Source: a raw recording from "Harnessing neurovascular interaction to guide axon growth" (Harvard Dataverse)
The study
The authors grow microvessels from human brain endothelial cells (hCMEC/D3, unlabelled) and GFP-labelled human brain vascular pericytes in a collagen/hyaluronan hydrogel inside a microfluidic device, with or without interstitial flow, and test their barrier function. No neurons or axons are described in this assay.

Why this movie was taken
It is one of many stage positions recorded for the barrier assay. 4-kDa FITC-dextran is perfused through the gel, outside the vessels. The file name is read as culture without flow; no thrombin (used in other recordings to disrupt the barrier) is named. Day 5 per the paper; pump rate and perfusion onset are unrecorded. Live, single confocal plane. Grey is 488 nm fluorescence, with GFP (bright cells) and dextran (diffuse) in the same channel; dye-excluding cells or lumens look dark. 59 frames, 61.1 s apart, 0 to 59.0 min, time 0 being frame 1; 0.82 µm/pixel. Smoothed and shrunk, one fixed contrast, gamma 0.7; brightness is not comparable between movies. Not registered: gel or focus drift can shift cells or take them out of the plane. Fields from one device may overlap, and a field need not contain a lumen.

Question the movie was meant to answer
How does dextran fluorescence change over time in different parts of the field, inside any vessel lumen compared with outside it?

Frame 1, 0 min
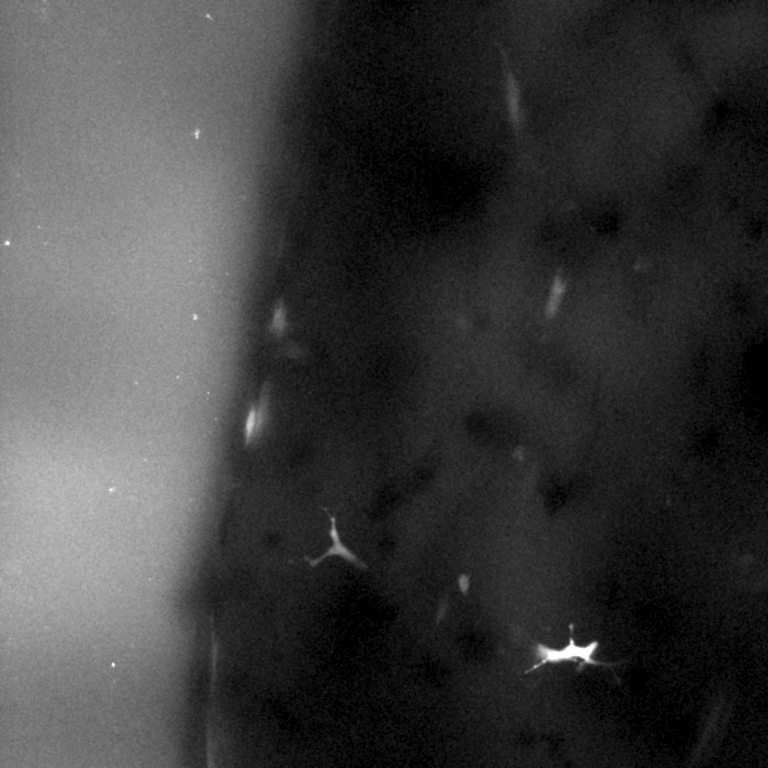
This is a small model of brain microvessel and surrounding matrix: human brain endothelial cells, which can assemble into tubes, and pericytes, which can support their barrier, share a collagen/hyaluronan gel. In brain capillaries, endothelial tight junctions restrict small hydrophilic molecules from slipping between cells. Here the 4-kDa dextran comes from outside the vessels, so a competent wall should keep a lumen darker than the gel around it, while a leaky one lets the lumen catch up.

At time 0 the dextran is very unevenly distributed. A broad, bright compartment with scattered specks meets a much darker, cell-containing region along a curved border; I read this as the dye-filled supply channel against the gel, though the frame alone cannot prove it. The gel's faint haze could be early dextran, out-of-focus light or background.

GFP-expressing pericytes take two forms: branched cells deeper in the gel extend several thin processes into the matrix, while spindle-shaped cells near the border lie roughly parallel to it, perhaps guided by that surface. Unlabelled endothelial cells may account for some dark patches, but no patch has a clear, continuous wall that identifies a lumen. The first test is therefore how dextran enters the gel; barrier function cannot yet be judged.

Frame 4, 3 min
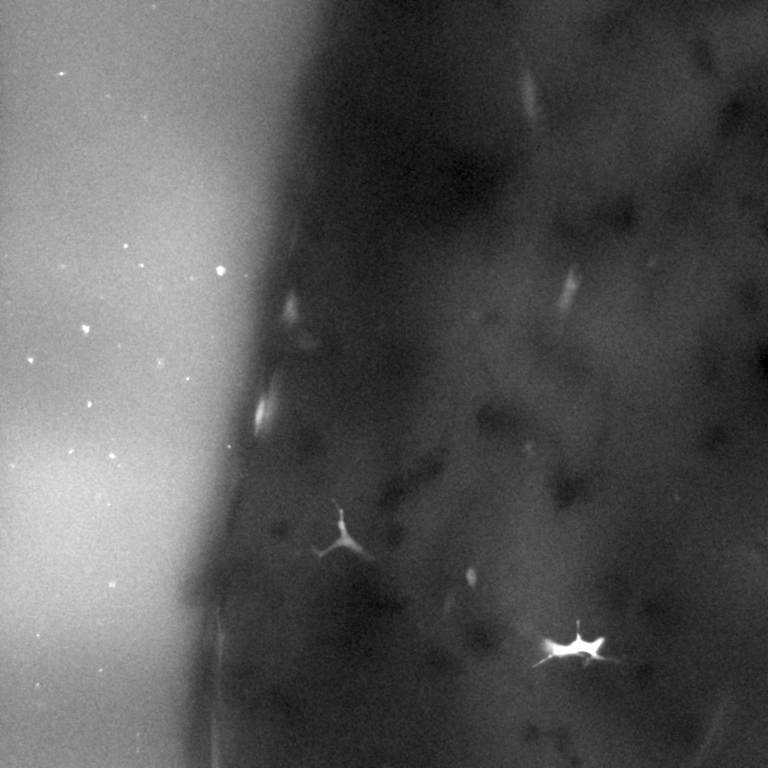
Dextran is building up in the gel: its signal roughly doubles over these three minutes, even far from the supply border. The compartment beyond the border brightens by about 30% too, so supply concentration is probably still rising, and some of the gel's gain could be light spilling from out-of-focus dye. The specks there take new positions in every frame, as particles suspended in fluid would, which strengthens the channel reading.

The gel beside the upper border stays darker than the gel deeper in. It started darker, though, and gains at least as much in proportion, so its dimness does not show that dye arrives from elsewhere. That band may hold less dye, or lie above or below something that blocks light.

Several dark patches become easier to see, as expected if unlabelled cells or closed spaces exclude dextran while the matrix fills. None shows a definable lumen, so barrier function remains untested.

The gel is deforming. In two minutes it moves away from the supply by about 12 µm near the border but only 7 µm at the brightest branched pericyte, then starts to return. The pericytes keep their shapes, so they are carried rather than migrating. A pressure change as pumping begins could do this, but no frame records the pump.

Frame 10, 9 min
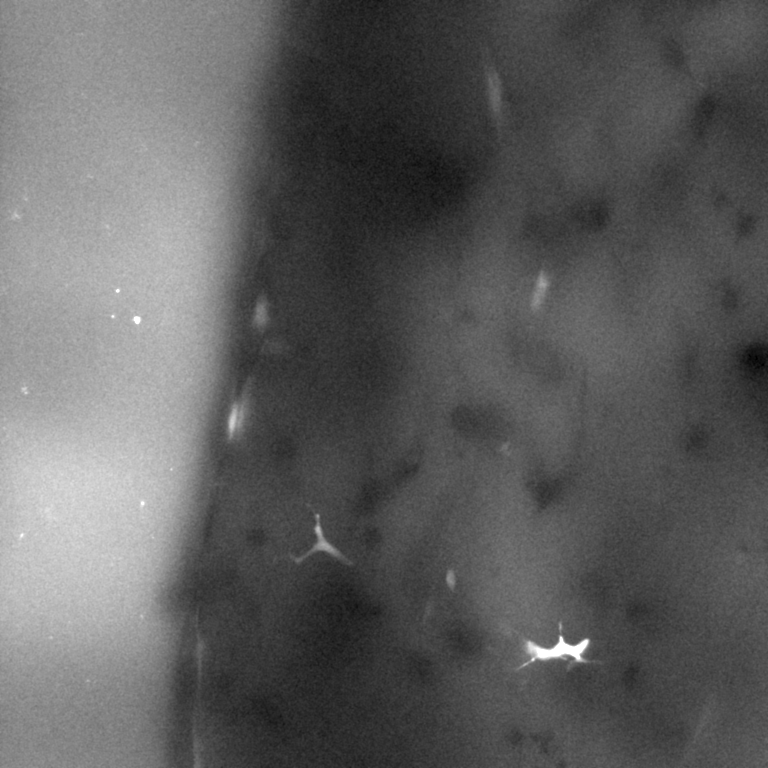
Dextran is still accumulating in the matrix: the deep gel brightens by about 60% while the supply compartment gains nothing. Spill of out-of-focus channel light is therefore a weak explanation for the rise. In proportion to what was already there, the gel gains more with distance from the border: about 40% in the dark band beside the upper border and nearly 90% farthest in. That is what dye spreading inward from this border would give, although entry from above or below cannot be excluded. The band's lower absolute level more probably reflects less dye or blocked light than a missing route.

Against the filling gel, an oval patch, an elongated branching one and a very dark rounded one stand out more clearly. Each keeps its shape, as expected if dye stays out of cell bodies or closed spaces. Unlabelled endothelial cells are likely candidates, but without a visible wall an intact lumen cannot be separated from a solid cell cluster.

The pericytes keep the same processes while the gel swings back toward the supply, about 24 µm near the border and 14 µm at the brightest branched pericyte. Roughly half of that comes in the first minute. The uneven shift means the gel is relaxing or stretching, not that the stage alone moved or that cells migrated.

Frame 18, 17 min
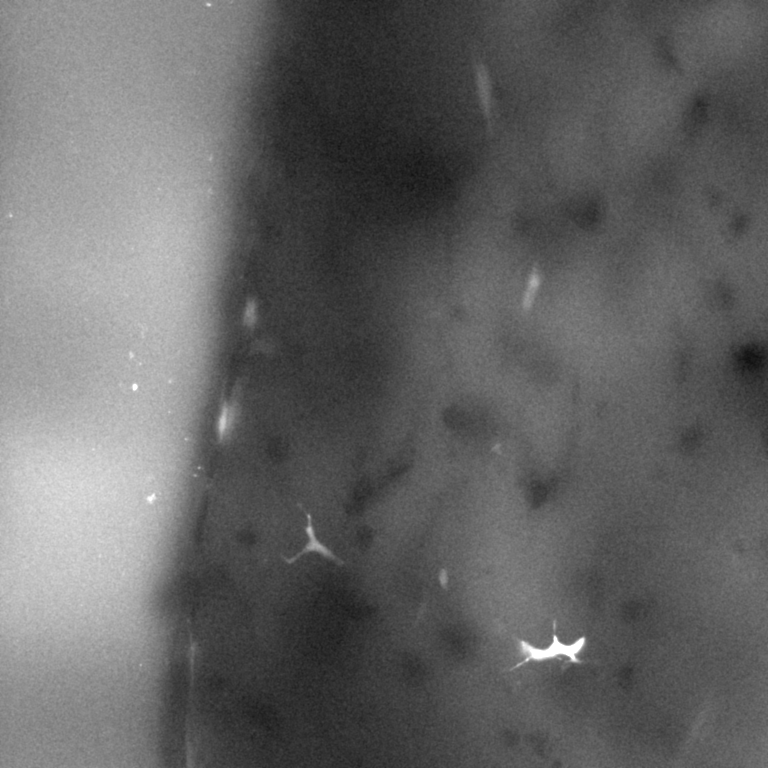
The matrix is still taking up dextran, more slowly: the deep gel gains about another 20% over eight minutes while the supply compartment stays level. The gel farthest from the border gains proportionally most, and the strip beside the lower border gains least because it is already closest to its final level. This ordering fits dye still spreading inward. The gel beside the upper border remains dim but rises in step, so it is not simply waiting for dye. The oval, branching and very dark rounded patches still exclude dye, and none shows a wall or a lumen that fills, so barrier function remains untested.

The gel itself keeps deforming. Cells near the border move about 8 µm toward the supply compartment, roughly twice as far as the brightest branched pericyte deep in the gel. Pure stage drift would move everything equally. The matrix may be swelling or being pushed from the opposite side, although tilt or focus drift could contribute. The pericytes keep their processes and appear to be carried passively.

From about 14 min, a few specks stay at the border while others keep moving, probably particles caught on the gel surface.

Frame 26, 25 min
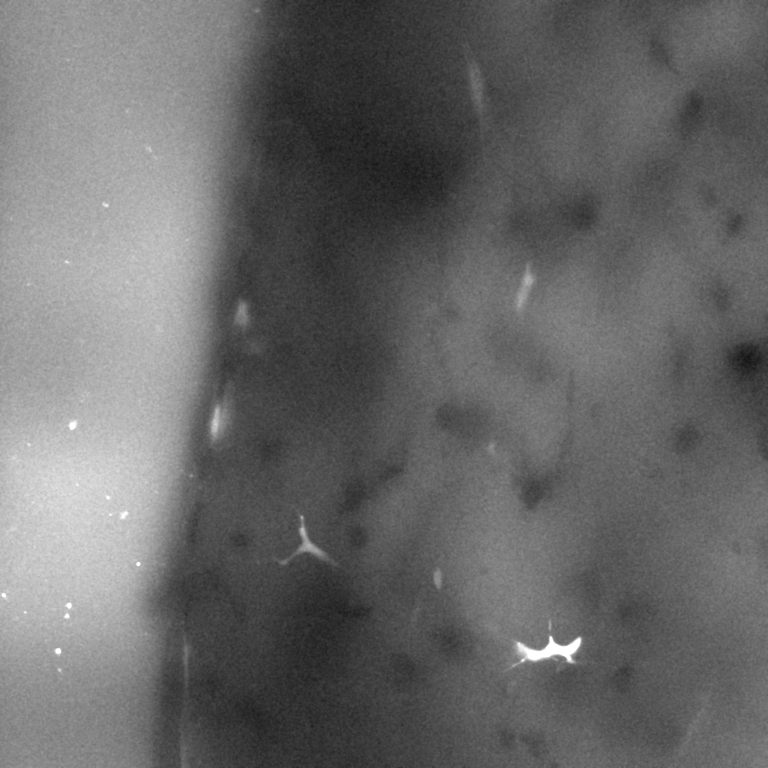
Dextran uptake has slowed but has not stopped: over eight minutes the deep gel gains about 10%, a steady rise, while the supply compartment stays level. The farthest gel gains nearly 15% and the strip beside the lower border only about 4%, so the deepest matrix is still catching up. A 4-kDa FITC-dextran diffuses at about 135 µm²/s in solution and only slightly slower in plain collagen gel (PMC3842966), so crossing a few hundred micrometres in several minutes, with a slow tail, is expected from diffusion. The matrix beside the upper border remains darker throughout. It more probably holds less dye, perhaps because of dense or cell-rich material, or lies above or below something that blocks light.

The matrix keeps creeping toward the supply side. Border pericytes move about 7 µm, twice as far as the brightest branched pericyte deep in the gel, which supports continued stretching. The pericytes keep their processes, so this is still passive transport. The deep spindle pericyte near the upper edge looks slightly longer, but a small focus drift could explain that.

The oval and very dark patches stay unfilled without a visible wall, so barrier function remains untested.

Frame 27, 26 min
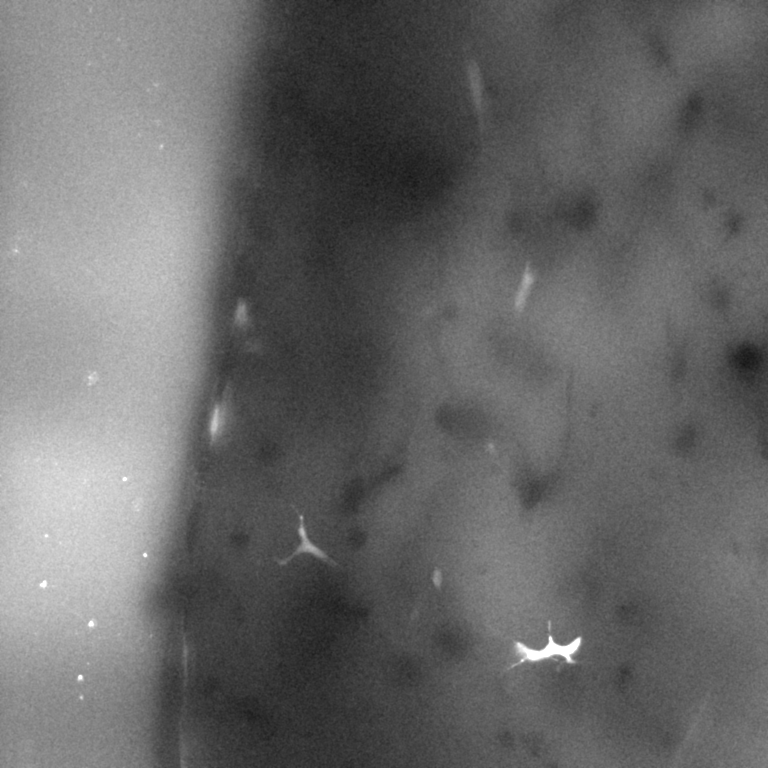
The matrix is still loading dextran slowly: over this minute the deep gel gains about 1%, a continuation of its steady rise, while the supply compartment does not change. So small a step is easily missed by eye, and one minute cannot show whether uptake is close to its end. The oval and branching patches and the three-armed pericyte look the same as a minute ago, so neither dye exclusion nor process growth has visibly changed. Border cells creep less than a micrometre toward the supply side, consistent with the passive gel motion already noted.

In the supply compartment, one pair of specks may reappear a short distance away with nearly the same spacing, but most of the roughly thirty specks have no counterpart that moved the same way. The fluid in this plane therefore exchanges its particles within a minute, by flow, settling or vertical movement, and one resembling pair cannot show that it is still. Whether dextran enters the gel by diffusion alone or is also carried by flow stays open. No patch fills or reveals a wall, so barrier function remains untested.

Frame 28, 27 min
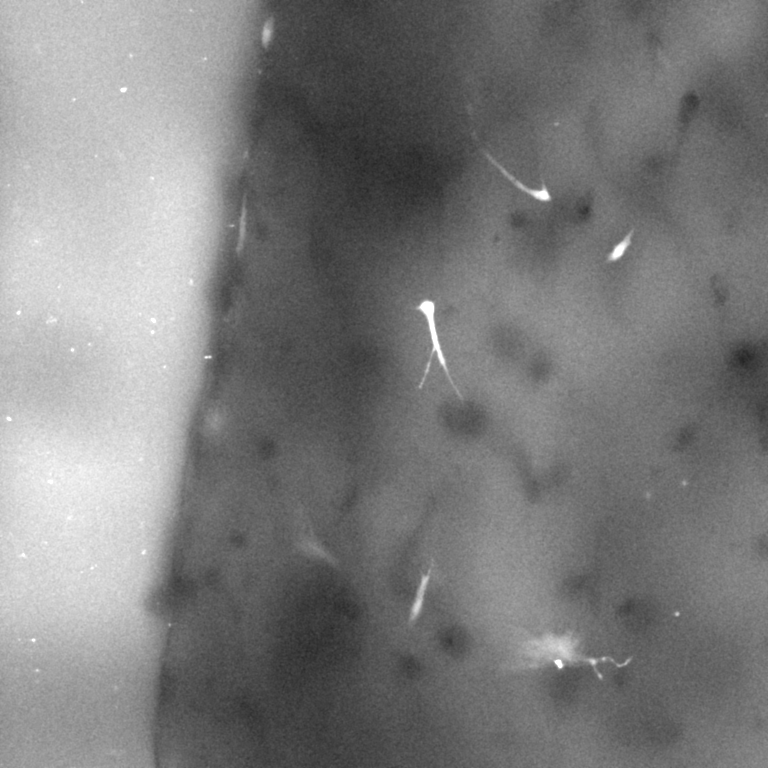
The living system probably did not change over this minute. The focal plane jumped to another depth, showing a different layer of pericytes. The three-armed pericyte blurs in place, while a rounded body with a forking process and a long, curved process appear fully formed, far too fast for growth or migration. The brightest branched pericyte becomes a haze beside a thin, wavy process, probably its own arm at this depth. The curved process begins near the former upper spindle, so I would correct that reading: the spindle may have been one slice of a longer, slanted cell.

The oval and very dark patches persist at this depth, so they may be thick bodies or shadows from another plane; two others sharpen into compact, rounded shapes, probably unlabelled cells. None shows a lumen wall.

The supply compartment looks brighter, but that step cannot be counted as dextran entry. Uptake needs a new baseline from here.

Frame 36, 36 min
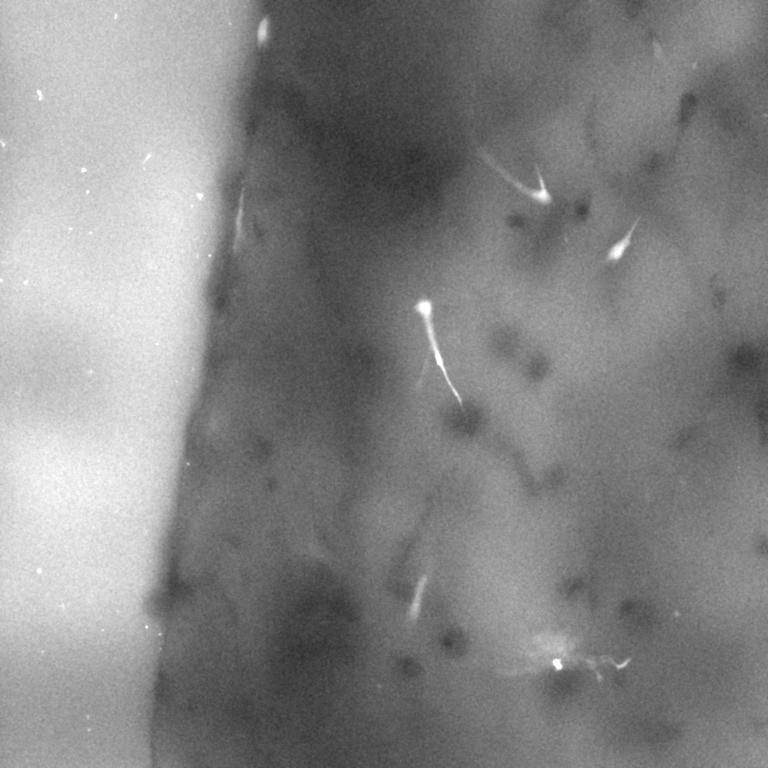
Dextran is still entering the matrix at this depth: over these nine minutes the deep gel gains about 10%, steadily, while the supply compartment gains only about 3%. Slow focus drift may alter the brightness a little, but the smaller change in the supply makes continued uptake the likelier cause. The band beside the upper border is still dark, though it rises too.

The pericytes show no convincing growth or retraction; the focal plane is probably still sliding slowly, in the direction of the earlier jump. The forked pericyte loses its shorter branch while its longer one sharpens, the curved cell's far end dims as a second spike emerges from its body, and the three-armed cell nearly vanishes. Such gradual, simultaneous trade-offs fit slanted cells crossing a thin plane, although a small real protrusion cannot be excluded.

The oval patch and branching strand read as one continuous dark structure, plausibly an endothelial cord. The forked pericyte's long process ends beside it, so the two may touch, but one plane cannot show contact. The strand stays darker than the gel without a visible wall or lumen.

Border pericytes creep only about 3 µm toward the supply side while the deepest structures barely move, so the gel keeps stretching, slowly.

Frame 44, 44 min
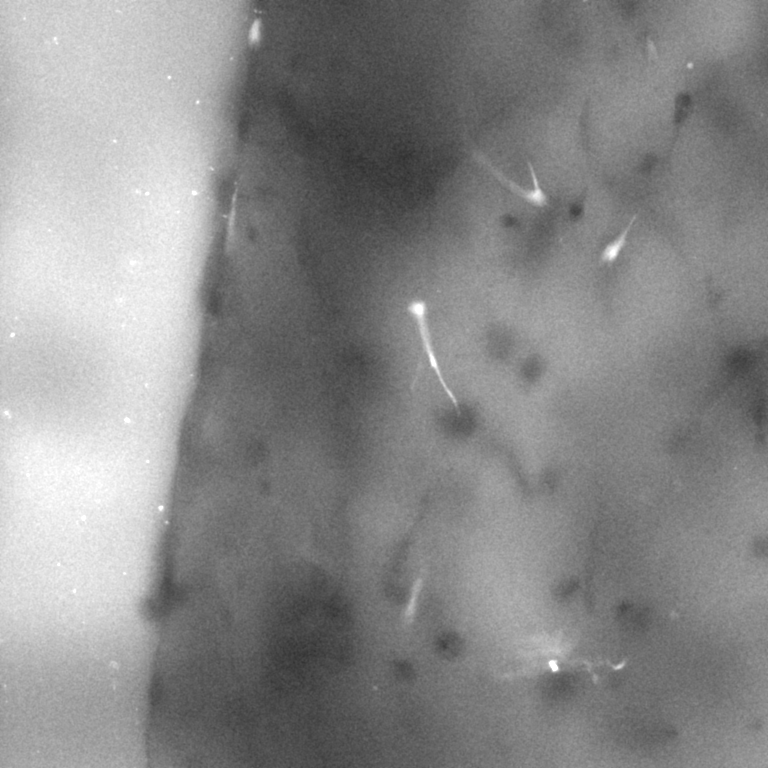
Dextran is still accumulating slowly in this plane: the deep gel gains about 8% over eight minutes while the supply compartment gains about 3%, so the gel continues to close the gap. The darker border band rises as well but remains dim. The matrix is still deforming. Border pericytes move about 6 µm toward the supply side, about twice as far as the branched pericyte and the rounded dark bodies deepest in the gel. The pericytes keep their main processes, so they are still being carried passively, and small changes in fine branches fit focus drift.

The broad dark areas keep their form and travel with the gel, whereas a dim patch in the supply compartment stays where it was. That favours dense or cell-rich material in or over the gel as the cause of its dark areas, more than uneven illumination. The forked pericyte's long process still ends beside the dark strand as both shift, compatible with attachment or shared transport.

Far from the border, a tailed dark body shows a slightly paler centre, possibly a cell with a vacuole or a narrow lumen in cross-section. Its brightness relative to the gel around it does not climb. Without a traceable wall or interior filling, barrier function remains untested.

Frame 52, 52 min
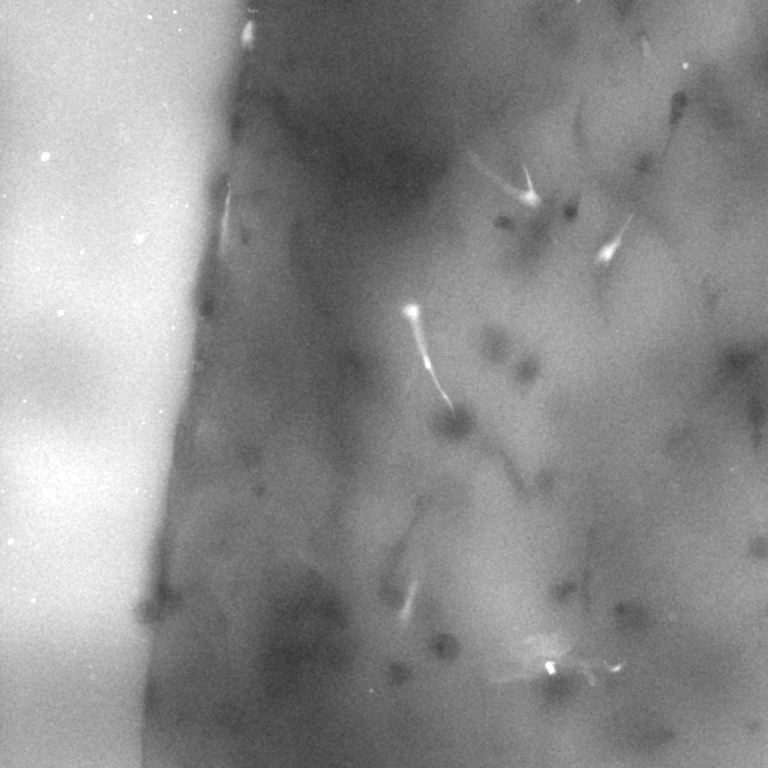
Dextran uptake is now close to keeping pace with its supply: over these eight minutes the deep gel gains about 4–5% and the supply compartment about 3%. The gel is therefore still brightening, but it closes little of the remaining gap. The dark strand, rounded bodies and tailed body also brighten, in the same proportion as the gel around them, and stay at about two-thirds of its level. A body that was filling should catch up; a constant ratio suits solid endothelial cells or sealed spaces seen through light from dye above and below, and a shadow from another plane could look the same. The tailed body still shows no wall that can be followed, so this is not evidence of an intact barrier.

The matrix keeps deforming slowly. The uppermost border pericyte moves about 6 µm toward the supply side, nearly twice as far as the tailed body at a similar height deep in the gel, which supports stretching. The branched pericyte lower down also moves less than the upper pericytes, so a slight rotation or shear probably adds to it, and distance from the border alone does not explain the motion.

The forked pericyte's faint side branch fades further while its long process still ends beside the strand. Slow focus drift explains this at least as well as retraction.

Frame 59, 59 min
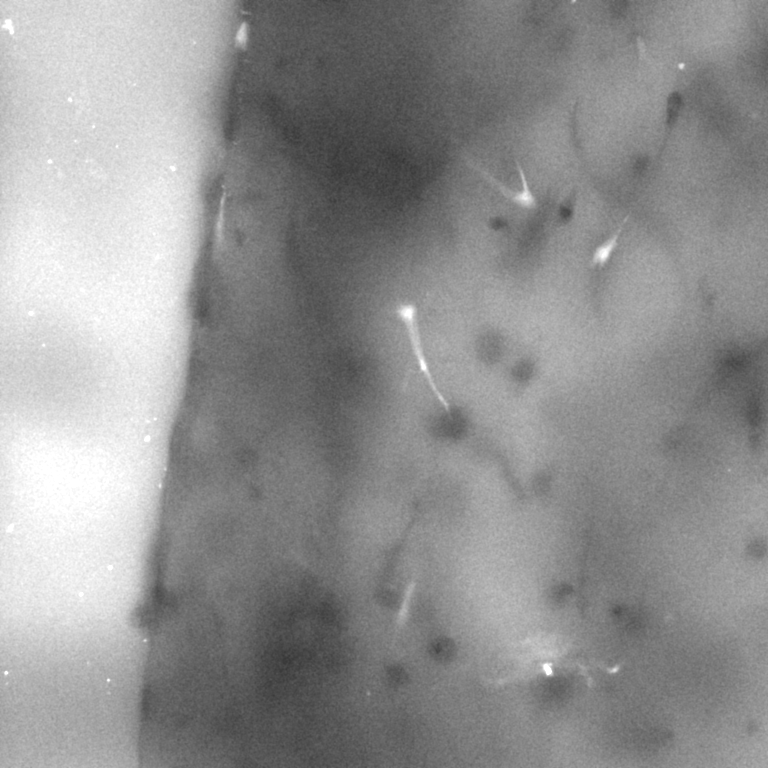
Dextran signal is still creeping up as the recording ends: the deep gel gains about 5% over seven minutes and the supply compartment about 4%, so relative to its supply the matrix is nearly steady. The darker border band and the dye-excluding bodies rise in the same proportion, and no body catches up with the gel around it, so nothing visibly fills.

A thin, curved dark line and the tail of the tailed body read as strands converging near the deep spindle-shaped pericyte. They may be slender endothelial processes forming part of a network, with the pericyte alongside. They were already faintly present, so slow focus drift probably reveals them rather than growth. The forked pericyte's process still ends beside the dark strand, but contact remains unproven.

Upper pericytes, including one well inside the gel, shift 4–5 µm toward the supply side, about twice as far as the lower branched pericyte. At similar height, the border pericyte also outpaces the tailed body deep in the gel. Slight rotation and stretching therefore act together.

Across the hour, this field shows dextran loading the matrix, fast at first and ever more slowly. Without an identifiable lumen, it cannot show whether the endothelial barrier is tight or leaky.

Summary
Endothelial cells and GFP-labelled pericytes share a collagen/hyaluronan gel beside a compartment that is probably the dextran supply. Dextran enters the matrix, while cell bodies and any sealed spaces should exclude it. The deep gel brightened about fourfold from 0 to 26 min, fastest in the first 9 min, while the supply levelled off after about 3 min. Half of that rise took 2–5 min near the border and 5–6.5 min about 400 µm in, which fits dye spreading inward from the supply; entry from above or below is not excluded. At 27 min the focal plane jumped, so brightness before and after cannot be compared. From 27 to 59 min the deep gel gained another 30% and the supply about 14%, so uptake slowed without stopping. In this second plane, dark rounded bodies and a strand, plausibly endothelial, stayed near two-thirds of the surrounding gel's brightness. The pericytes kept their main processes, and no migration could be separated from gel motion. The gel first moved away from the supply for two minutes, rebounded, then crept toward it unevenly, with stretching and slight rotation.

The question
This movie answers the question partly. Outside any vessel, dextran signal in the deep gel rises throughout: about 1.8-fold in 3 min, a further 60% by 9 min, 20% by 17 min and 10% by 25 min. In the second plane its level relative to the supply climbs from 0.52 to 0.57 by 44 min and to 0.59 by 59 min, so it is approaching a steady state by the end. The gel remains dimmer than the supply compartment, and a band near the upper border remains dimmer still. That band fills in proportion and its dark areas travel with the gel, so dense or cell-rich material probably holds less dye or blocks light. Inside versus outside a lumen cannot be compared: no dark body shows a traceable wall. The tailed body's paler centre at 44 min is only a candidate lumen. Persistent darkness could mean solid cells, sealed spaces or shadows, so barrier tightness is not measured.

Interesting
1. A pericyte's long process ends beside the dark strand at 44 and 59 min, and both shift together. The pericyte may be contacting an endothelial cord, an early step in vessel coverage; in 3D fibrin co-cultures, pericytes are recruited to the outer surface of endothelial tubes over 3–5 days (PMC3877341). Confidence is low to moderate, because shared gel motion explains the joint shift. Z-stacks with CD31 and basement-membrane staining would test contact.

2. Spindle-shaped pericytes lie along the gel border in both planes, while some deeper cells branch. The edge may guide pericytes through tension, stiffness or soluble cues. Confidence is moderate for the alignment but low for its cause, since few cells are visible and some deep cells are also spindle-shaped. Orientation could be measured across many fields, with contractility inhibited or gel stiffness varied.

3. The gel edge is pushed inward about 12 µm in the first two minutes, rebounds within minutes and then creeps toward the supply, always farther at the border than at the deep branched cell. In another field of the same device, cells move only a few micrometres, so this is local deformation rather than stage drift. Pump pressure, swelling or cell traction could each contribute. Confidence is high for uneven motion and low for its cause. Recording pump pressure, embedding beads in gels with and without cells, and inhibiting myosin would separate these.

